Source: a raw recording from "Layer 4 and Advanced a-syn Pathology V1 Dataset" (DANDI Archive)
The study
Alpha-synuclein preformed fibrils, which seed Lewy-like aggregates, were injected into mouse primary visual cortex (V1), and neuronal calcium was imaged there in vivo: in layer 4 at 3-6 months, and at an advanced stage at 11-13 months in Thy1-jRGECO1a mice.

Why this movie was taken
It is one of many runs, spontaneous or with visual stimulation, collected to follow V1 activity. This is a spontaneous run 11 months after injection; the file does not say whether the mouse got fibrils or was a control. Two-photon imaging of jRGECO1a, a red calcium indicator in excitatory neurons, brighter when they fire; it does not label aggregates. Left: fluorescence, fixed contrast. Right: rise above baseline (dF/F against each pixel's 30th percentile in this clip), black 0% to white +43%; fine speckle is noise and embossed edges are tissue motion. The clip covers 59.6 s (raw frames 972-1571 of 3000, imaged at 10 Hz, 4 averaged per frame, about 0.4 s each), rigidly aligned and smoothed in time and space, so brief or faint events are blunted. Scale, depth and behavioural state are not given; the view may be rotated or mirrored. The excerpt was not chosen for its content and may be uneventful.

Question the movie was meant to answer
Does calcium fluorescence change during this spontaneous run, and if so where, when and in how many places?

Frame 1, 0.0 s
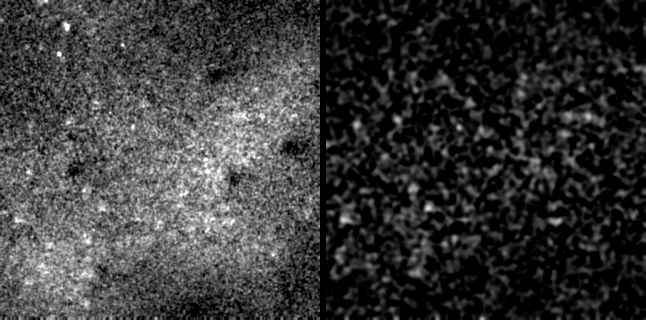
The tissue is living mouse V1, where excitatory neurons carry jRGECO1a, an indicator that brightens when spikes open voltage-gated channels and calcium enters the cytoplasm, then dims over several hundred milliseconds as pumps and exchangers clear it. Without a visual stimulus, recurrent cortical and thalamic input, shaped by inhibition and arousal, still drives firing, usually in sparse cells with occasional shared neuropil waves. Alpha-synuclein aggregates, if this mouse was seeded, could disturb synapses and excitability, but the indicator cannot show them and the mouse's group is unknown.

At this moment the network looks quiet. Resting fluorescence comes mainly from a diffuse mesh of dendrites and axons, with few clear cell bodies; the dark gaps in it are probably vessels or unlabelled somata. The compact bright points near one corner show no matching rise above baseline. They may be jRGECO1a trapped in lysosomes, known in Thy1-jRGECO1a mice (PMC6181368) and poorly responsive to calcium (PMC4846379), or autofluorescent lipofuscin, common in aged cortex. The dF/F map is mostly noise-scale speckle. A neighbouring pair of spots and a small crescent stand slightly above it, perhaps weak local calcium or residual motion, so I would not call either a cell firing unless it persists or recurs at the same site.

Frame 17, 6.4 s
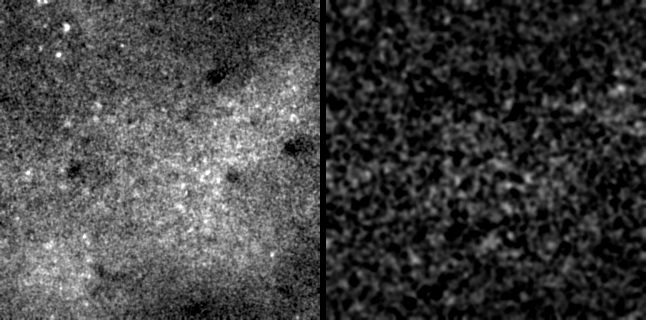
The excitatory network stays mostly quiet, then its neuropil brightens faintly and broadly. At 0.4–0.8 s one small spot above and to the left of the central dark gap and another near the edge rise above baseline, and around 1.6–2 s a few others appear in the brighter mesh nearer that edge. Each fades within about a second, which would fit short spike bursts in a dendrite or small soma, but single weak flickers cannot be told from noise or slight motion.

Mean fluorescence is lowest near 4 s. By 5.2 s it has risen by about 6% across the field; it dips at 6.0 s and recovers at 6.4 s, without any cell body standing out. Many dendrites and axons sharing weak input, perhaps with an arousal shift, could produce this. The pattern of fine structures also begins to drift from about 5 s, so a small change in focal depth remains a rival. The brightest compact point stays steady, as expected of trapped indicator or autofluorescence rather than a firing cell, and that argues against a uniform change in illumination. The pair and crescent at 0 s did not persist, so they were probably noise.

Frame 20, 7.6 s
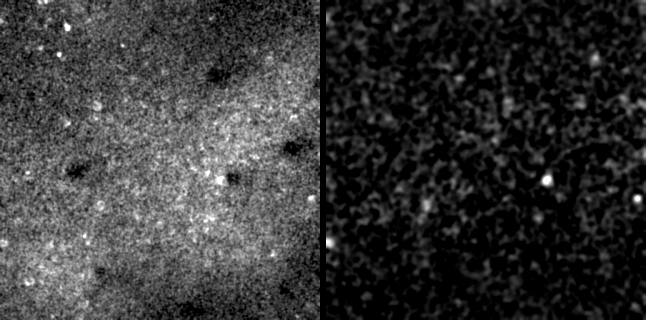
Individual excitatory neurons or their dendrites now appear to fire on their own while the shared neuropil signal falls away. The diffuse rise lasts through 6.8 s, then fades by 7.6 s. A compact spot at the field's edge begins to brighten at 6.8 s, is strong at 7.2 s and persists. A second, on the rim of the central dark gap, begins to rise at 6.8 s, is clear at 7.2 s and is stronger at 7.6 s, when a third emerges at the opposite edge. This staggered onset fits separate spike bursts, each admitting calcium into a small soma or dendrite, rather than one synchronous wave. None of the earlier flickers lay at the central spot's position, so this is its first clear transient.

Focal movement remains a rival: between 6.8 and 7.2 s the dark gap across the field sharpens and small rings become clearer, so tissue probably shifted slightly in depth. The drift runs steadily one way through this interval, however, while the shared signal first peaks and then falls, so drift alone explains the diffuse rise poorly. Two fainter spots remain uncertain.

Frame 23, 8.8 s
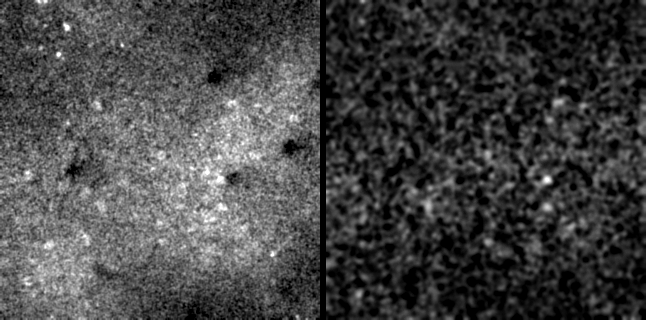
Several small excitatory structures probably fire in separate bursts, with calcium clearing at different times. The spot beside the central dark gap stays strong through 8.4 s and weakens by 8.8 s, which suggests repeated spikes followed by calcium extrusion. One of the uncertain faint spots, on a small ring left of centre, strengthens at 8.0 s, holds at 8.4 s and becomes dim and diffuse by 8.8 s. The ring could be a soma whose nucleus excludes indicator, making a real transient more likely there.

The edge spots are less secure. One falls sharply by 8.0 s; the opposite one is gone by 8.4 s, when the upper dark gap sharpens and several rings blur, so that loss may reflect a depth shift. The central spot survives this shift, favouring calcium. At 8.8 s a low rise spreads across the field, with a new spot below the central one and another higher up; shared neuropil input could explain the spread, but so could the focal change.

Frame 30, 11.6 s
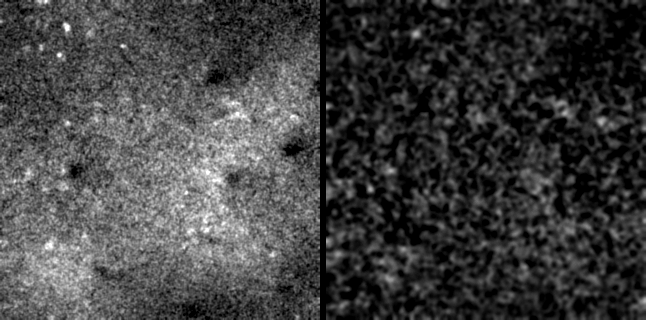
Shared neuropil activity reaches its strongest level so far, and several excitatory structures fire separate, short bursts on top of it. The mean over the field is raised by about 5% at 8.8–9.2 s, dips only partly at 9.6–10.0 s and peaks at about 6% at 10.8 s before falling. The arrangement of fine structures changes little from 10.0 to 11.6 s, so common input to dendrites and axons explains this peak better than a depth shift.

The central spot is fading by 9.2 s as calcium clears, while a neighbour below and to its right flares and shrinks to a faint patch by 9.6 s. A lower central structure is strong at 10.0–10.4 s, about 34% above baseline, and declines to about 20% by 10.8 s. By 10.4 s a structure beside the left-hand dark gap is clearly brighter, in raw fluorescence too. It holds at 10.8 s, weakens at 11.2 s and is nearly gone by 11.6 s, a decay that suits calcium extrusion after a spike burst. A ring above the right-hand dark gap rises at 10.4 s, peaks at 10.8 s and then declines. These staggered peaks suggest separate neurons or dendrites, perhaps biased by the same input.

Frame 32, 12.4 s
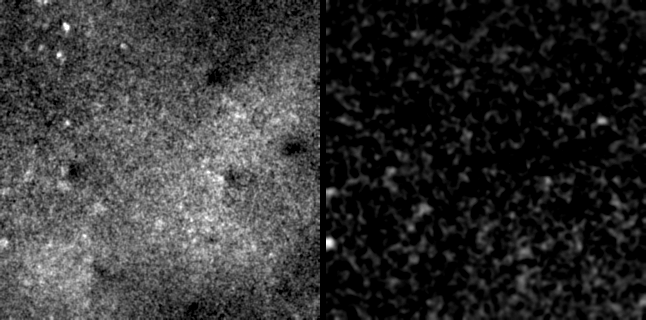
A few excitatory structures fire again, apparently independently, while the shared neuropil signal falls. At 12.0 s a compact spot on the rim of the central dark gap brightens in raw fluorescence too, about 33% above baseline, then is weaker by 12.4 s, as expected if a brief spike burst admitted calcium that was soon cleared. Its position matches the spot active near 8 s, so the same neuron or dendrite has probably fired again. Above the right-hand gap, the site that brightens at 12.0 s lies clearly to one side of the ring active at 10.8 s, so a different structure is probably responding.

A spot at the left edge rises by 12.0 s and strengthens by 12.4 s, with a weaker neighbour above it. Both may be active, though tissue sliding into view could mimic this. A loose patch left of centre is still uncertain.

The background drops across nearly the whole field by 12.4 s, about 8% below its 10.8 s peak. The arrangement of fine structures shifts little during this fall, so reduced shared input is the better explanation, although some softening leaves room for a depth contribution.

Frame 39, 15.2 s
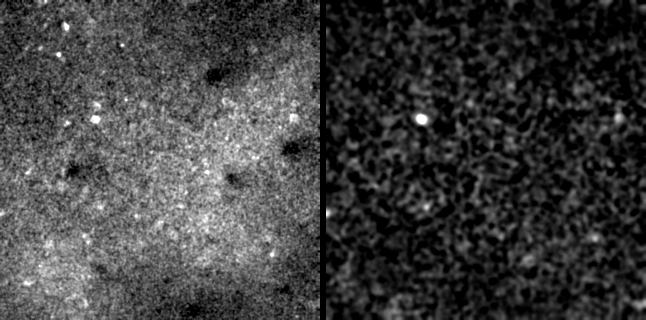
One excitatory soma or dendrite now produces the clearest transient so far. Lying above the left-hand dark gap, it is weakly raised at 14.4 s, strong at 14.8 s, and brighter and larger at 15.2 s, about 52% above baseline and clear in raw fluorescence too. Continued spiking probably admits calcium faster than pumps and exchangers remove it. A neighbour just above recovers from a similar low at 13 s but reaches only about 14%, so refocusing probably contributes part of both rises, while the much larger excess in the lower cell favours calcium.

Earlier, the shared signal stays low through 13.2 s and rises diffusely by 14.4 s as dots and rings sharpen; this pairing means a depth shift may contribute to the return, although shared input may too. The strong left-edge spot has faded by 13.2 s. At 13.2–13.6 s weaker spots come and go below centre, beside the upper gap and below the right-hand gap, possibly short bursts during unstable focus. Above that right-hand gap, a small ring is modestly raised at 14.8–15.2 s; it matches the position of the ring active at 10.8 s, so the same cell has probably been activated again.

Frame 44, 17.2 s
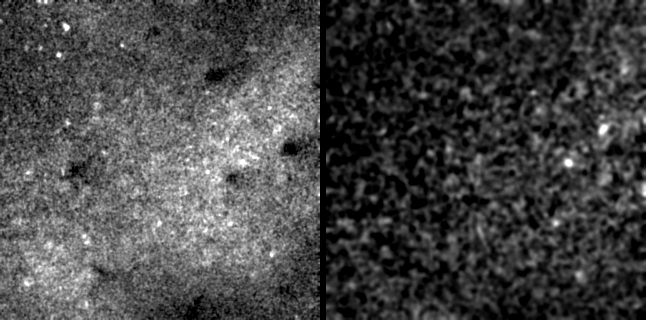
The strongly active excitatory structure above the left-hand dark gap stops firing, or nearly so, and clears its calcium. It is still strong at 15.6 s, about 48% above baseline, then falls to 35% at 16.0 s, 23% at 16.4 s and 8% by 16.8 s. Its neighbour stays visible through 16.4 s and loses far less, so most of this fall probably reflects pumps and exchangers outpacing calcium entry; that neighbour then dims too, so late defocus may contribute.

Two structures on the other side then brighten at 16.8 s and strengthen by 17.2 s, in raw fluorescence too. One lies above and to the right of the central gap, clearly apart from the site on that gap's rim that fired earlier; it was already slightly raised at 16.0 s. The other lies just above the right-hand gap, near but offset from the structures active there before. Their overlapping rise suggests common input, although chance coincidence is possible. The pattern of fine structures is steady as they strengthen, so refocusing is a poor explanation. Neuropil around them also rises, more on their half of the field than on the other, which supports shared local input. A new edge spot at 17.2 s is less certain.

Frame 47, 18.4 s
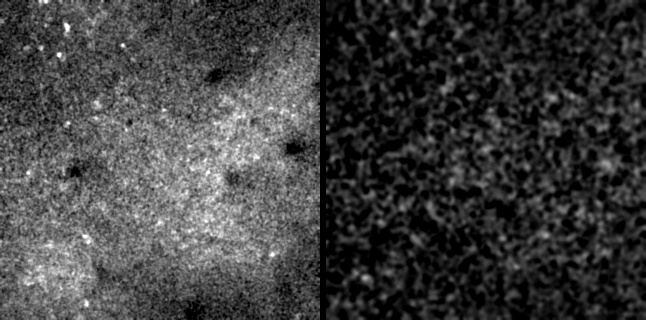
Neuropil on the right carries a brief, shared signal while the pair of excitatory structures beside the central and right-hand gaps is active, and both then fall together. At 17.6 s the pair is still strong and the surrounding mesh is raised by about 8–9%, compared with about 4% over the left half. The rise is therefore broad but strongest around the pair. This fits local axons and dendrites receiving common input, and supports shared drive to the pair.

By 18.0 s both spots have weakened but remain about 30% above baseline, and by 18.4 s they are nearly lost. Calcium extrusion over about a second fits this fall, but the left-hand gap sharpens at 18.0 s and bright mesh around the central gap loses definition, so a depth shift may have hastened the near-simultaneous loss. The edge spot, still present at 17.6 s, disappears at the same step.

Below the right-hand gap, a patch about 33% above baseline at 17.6–18.0 s fades more slowly and is weaker by 18.4 s, possibly separate dendritic activity. A faint new patch near the lower-left corner at 18.0–18.4 s is ambiguous.

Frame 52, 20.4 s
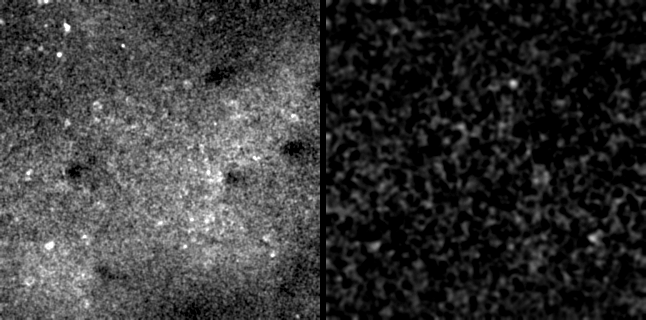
Two separate excitatory structures probably fire overlapping spike bursts after a brief lull, with calcium clearing by the end. The weak shared neuropil signal is gone by 18.8 s. Beside the upper dark gap, a small spot rises faintly at 19.2 s, stays strong through 19.6–20.0 s and dims by 20.4 s. Toward the lower right, another appears at 19.6 s, peaks at 20.0 s and drops sharply by 20.4 s. Both brighten in raw fluorescence, and the compact point beside the second stays nearly steady, which favours calcium over refocusing. Their distance and staggered onset suggest separate neurons or dendrites, though common input is possible.

The bright lower-left structure that emerges at 19.2 s shows only a modest dF/F rise, so it has probably returned to focus from an already bright baseline. A bottom patch at 19.6–20.0 s is less certain. At 20.4 s a faint patch near the central gap could be weak activity at the recurrent site or noise.

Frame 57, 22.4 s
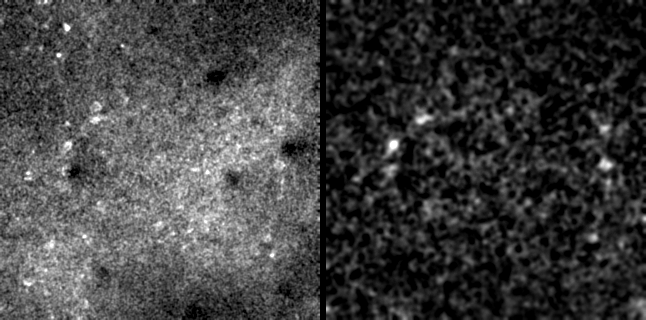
Several excitatory structures on opposite sides of the field probably begin firing within about a second of one another, after a quieter spell. Until 21.2 s only the site on the rim of the central gap shows a rise, about 26%, at the position active near 8 and 12 s; it weakens by 21.6 s. Two spots flanking the right-hand gap then emerge at 21.6 s. The upper, at the same place as the burst near 17 s, is strongest at 22.0 s and fading by 22.4 s. The lower is still strengthening, so they probably belong to separate neurons or dendrites clearing calcium at different times.

By 22.0 s two spots brighten around the left-hand gap. By 22.4 s the upper strengthens to about 59% above baseline, in raw fluorescence too, as the lower weakens. The lower cell of the pair above that gap, strongly active near 15 s, rises again to about 35% while its neighbour barely changes.

This clustering, with a diffuse rise at 22.4 s, could reflect shared input that recruits separate neurons. The upper gap sharpens and some mesh fades at 22.0 s, so a small depth shift may contribute, but the opposing changes among neighbours favour real calcium activity.

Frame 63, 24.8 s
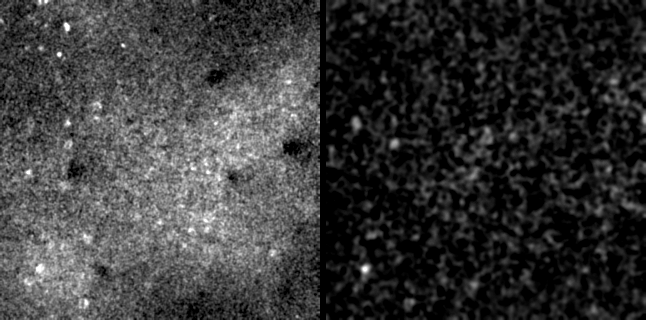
The cluster of excitatory structures stops firing over about a second, the network falls back toward baseline, and a different structure then becomes active alone. The spot above the left-hand gap stays strong at 22.8 s but is about half as raised at 23.2 s and near baseline by 23.6 s. In the pair farther above, the lower cell fades from 22.4 s while the upper reaches about 23% at 23.2 s. The spot below the right-hand gap peaks at 22.8 s, is almost as high at 23.2 s and becomes a faint streak by 23.6 s. Calcium extrusion after staggered bursts fits this. The arrangement of fine structures is steady from 23.2 to 23.6 s, so defocus is a weaker explanation for the losses.

The diffuse rise, about 4% at 22.8–23.2 s, fades over the same period. By 24.0 s the shared signal is low, leaving one weak spot above and to the left of the central gap, present from 23.2 s, perhaps low-rate firing. A lower-left structure rises at 24.4 s and is bright by 24.8 s, in raw fluorescence too. A nearby point does not brighten with it, favouring calcium entry over refocusing, though its decay is still unseen. The left-hand structure is faintly raised again.

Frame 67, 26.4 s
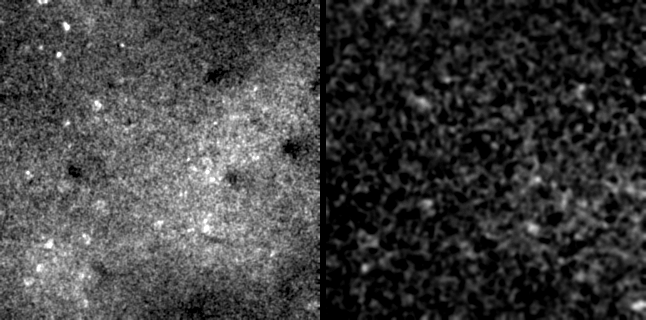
Two excitatory structures fire overlapping bursts and begin to clear their calcium, then neuropil on the opposite side becomes weakly active. The lower-left structure stays strong at 25.2 s and declines slowly, from about 34% above baseline at its peak to about 22% by 26.4 s, which would fit continued low-rate spiking as calcium is extruded. Meanwhile a ring between it and the central gap, at the position active near 8 s, appears at 25.2 s, peaks near 45% at 25.6 s in raw fluorescence too, and falls to about half that by 26.4 s. This rise and gradual fall fit a short spike burst followed by calcium extrusion.

At 26.0 s a diffuse rise begins below and to the right of the central gap. By 26.4 s that quarter of the field is raised by about 6%, far more than the lower-left quarter, with brighter spots below and beside that gap. Shared input to local axons and dendrites explains this regional pattern well. The upper gap smears at 25.6–26.0 s, but most fine structures keep their arrangement from 26.0 to 26.4 s, so refocusing is a weaker explanation. A rise above the left-hand gap, in the upper cell of that pair, is still modest.

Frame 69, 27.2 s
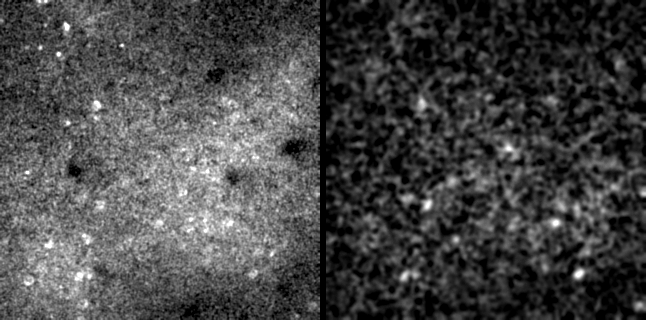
Excitatory structures at scattered sites begin separate bursts while the regional neuropil rise spreads into a field-wide one, the largest since the opening 20 s. The small ring below the left-hand gap, down to about half its 25.6 s peak at 26.4 s, is strong by 26.8 s and still about 43% above baseline at 27.2 s, so the same cell has probably fired again. Toward the lower right, a ring-like structure, probably a soma, appears at 26.8 s and is about 51% above baseline at 27.2 s, in raw fluorescence too. A nearby compact point changes little, favouring calcium entry over refocusing. It lies well below the structure active there near 20 s, so it is a different site. The upper cell of the pair above the left-hand gap also reaches about 28%, while the lower one stays low.

By 27.2 s new spots rise below and above-left of the central gap, and a lower-left pair brightens, while the earlier spot below the gap has faded. Every quarter of the field is raised by about 5–7%. Fine structures hold their arrangement closely as this develops, so common input recruiting separate neurons is more likely than a depth shift, although local changes in the mesh at 27.2 s leave some room for one.

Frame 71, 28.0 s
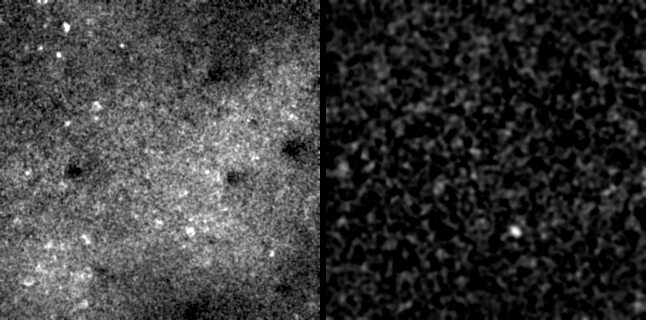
One excitatory structure, probably a soma, begins a strong burst as the rest of the network falls back toward baseline. It lies below and to the left of the central gap, where a loose patch is faintly raised at 27.2 s, clearer at 27.6 s and compact and strong by 28.0 s, about 32% above baseline and in raw fluorescence too. Its position matches the structure that fired near 10 s, so the same neuron has probably become active again. Its rise against a falling background favours spike-driven calcium entry over refocusing, though its decay is still unseen.

Elsewhere the field-wide neuropil rise drops by 27.6 s and is nearly gone by 28.0 s. The lower-right ring and the ring below the left-hand gap weaken sharply at the first step, while the spot below the central gap holds through 27.6 s before disappearing. Calcium extrusion after separate bursts fits these staggered losses, and the end of shared input fits the diffuse fall. The upper gap smears and the lower-left structures soften by 28.0 s, so a slight depth drift may add to the final losses, but it begins only after much of the signal has fallen.

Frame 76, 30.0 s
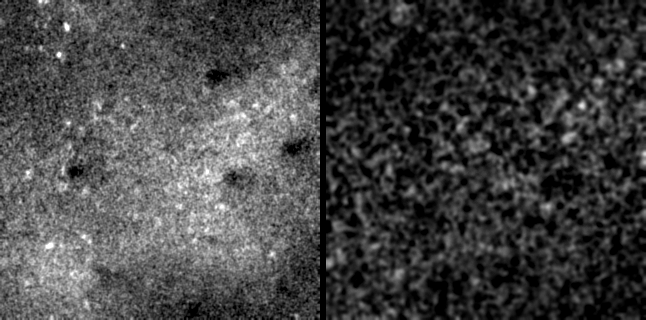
The active soma-like structure below and to the left of the central gap ends its burst, the network falls to a quiet low, and shared neuropil signal then returns. That structure is clearly dimmer by 28.4 s and lost by 28.8 s, supplying the missing decay. Calcium extrusion after spiking fits, though the upper gap begins to sharpen at 28.8 s, so defocus may have hastened the final loss.

No structure stands out at 28.8 s. A faint rise begins by 29.2 s, covers most of the field by 29.6 s and strengthens by 30.0 s, about 6% above the low. It is clearest at 29.6 s in the mesh between the upper and right-hand gaps, where two small spots emerge. Shared input to dendrites and axons, perhaps recruiting a few neurons, could explain this. The bright lower-left structure and rings beside the left-hand gap return over the same second, as the pair above that gap fades, so the tissue is probably drifting in depth. That drift runs one way from about 28 s, through both the fall and the rise, so it may contribute but does not account for their opposite directions. The new spots need to persist to count as firing.

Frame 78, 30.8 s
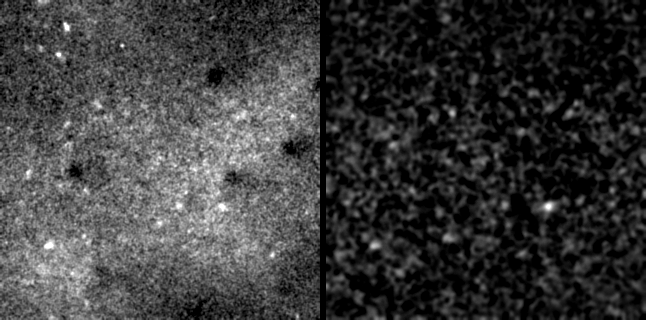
One excitatory structure just below the central gap probably begins a burst as shared neuropil signal falls away. It is moderately raised at 30.0 s, strong by 30.4 s, about 40% above baseline, and still strong at 30.8 s, in raw fluorescence too. The sharp rise followed by a hold fits spikes admitting calcium about as fast as it is extruded. The same position brightened near 9 s, so this is probably a second burst there. A bright neighbour to its left also becomes clearer in raw fluorescence but shows little dF/F rise, so refocusing alone explains the active site poorly, though its decay is still unseen.

The diffuse rise weakens by 30.4 s and has fallen by more than half by 30.8 s. The two small spots between the upper and right-hand gaps fade into a faint streak, so they remain unconfirmed as firing. The arrangement of fine structures changes little over this step, although the upper gap becomes rounder, so subsiding shared input explains most of the fall better than further depth drift. The bright lower-left structure's modest rise is ambiguous.

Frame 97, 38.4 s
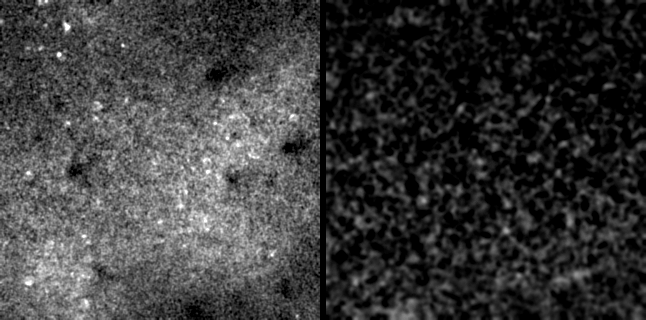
The excitatory network settles into lower shared activity, interrupted by brief local bursts and one clear shared rise. The structure below the central gap is nearly back to baseline by 32.0 s, completing its transient, although the bright lower-left structure vanishes too, so defocus may have helped. A right-edge spot at the position active near 7 s is strong at 31.6–32.0 s and gone by 33.2 s.

The lower member of the pair above the left-hand gap, probably the neuron that fired strongly near 15 s, is raised at 32.0 s, dips at 32.8–33.2 s and reaches about 31% at 34.0 s. The upper member stays at or below baseline then, which favours two separate bursts over refocusing; it rises modestly, to about 22%, only at 35.2 s.

The strongest event comes at 35.2–36.0 s, when two neighbouring structures between the left-hand and central gaps brighten together, one to about 51% at 35.6 s and the other to about 34%. Field-wide signal rises by about 5% at 35.2 s while structures stay in place, so common input is likely. A spot to the left of the upper gap is active at 35.6–36.0 s and lost by 37.2 s. A left-edge spot, strongest at 35.6 s, could be tissue sliding into view.

By 38.4 s no site stands out. Sharp rings between the central and right-hand gaps, probably somata with indicator-free nuclei, lack a matching rise, so being in focus does not mean they are firing. A weak diffuse rise of about 4% has appeared in the lower field.

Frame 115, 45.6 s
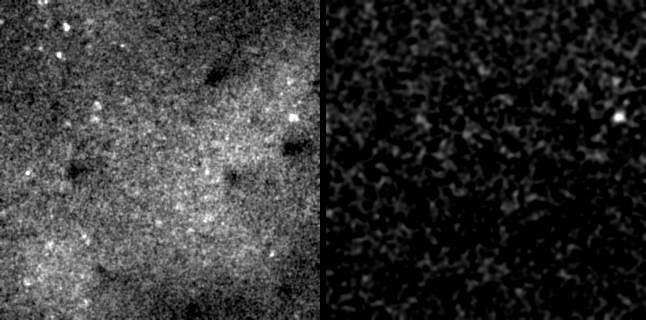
The excitatory network opens this stretch with a strong local burst toward the lower right, then fires sparsely at other sites. At 38.8–39.2 s a probable soma there reaches about 57% above baseline, at the position active near 27 s. A neighbour above it peaks at about 42% as the first begins to fall, and neuropil in that quarter rises by about 7%, far more than in the upper field. Fine structures barely shift, so local shared input is likely.

A site above and to the left of the central gap is active at 39.2–39.6 s; it sits apart from the rim site that fired near 8 and 12 s. By 40.8 s it is lost and a structure below and left of the gap is raised instead, with a weak diffuse rise and several smaller spots. Shared input could link these. The rim site itself brightens again, to about 20%, at 42.4 s, when the field is near its low.

By 43.2–44.4 s little stands out. A compact ring above the right-hand gap, probably a soma, brightens at 45.2 s and strongly at 45.6 s, in raw fluorescence too. It is the ring raised near 10.8 and 15 s, and it was visible at 38.4 s without a matching rise, so focus alone explains it poorly; spike-driven calcium entry is likelier. The low background argues for local firing, though its decay is still unseen.

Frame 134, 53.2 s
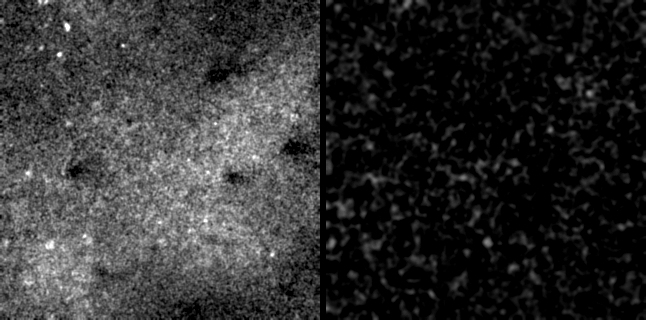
The strongly active soma above the right-hand gap ends its burst, and weak shared activity then seems to pass from the lower-left neuropil to the right side before the network quiets. The burst falls by about a third at 46.0 s and is lost by 46.8 s, yet a dim ring remains at that site, so calcium extrusion explains the loss better than defocus; this completes the transient.

A weak rise of about 3–4% favours the lower-left quarter at 47.2–48.0 s, while the upper half stays near baseline. A lower-left ring brightens with it by about 19%, possibly from its own calcium or from refocusing. By 48.8–49.6 s the rise, now only 2–3%, is instead concentrated around the central and right-hand gaps. A compact spot on the near side of the right-hand gap reaches about 38% at 50.0 s, in raw fluorescence too. Local shared input that recruits a few neurons or dendrites could produce this. Fine structures shift little at this time, so uneven tissue tilt is a weaker explanation.

Only a weak patch remains at 50.8 s, and the field is near baseline by 52.0 s. At 53.2 s the pair above the left-hand gap softens, so defocus may deepen this low. A small spot below and left of the central gap is unconfirmed.

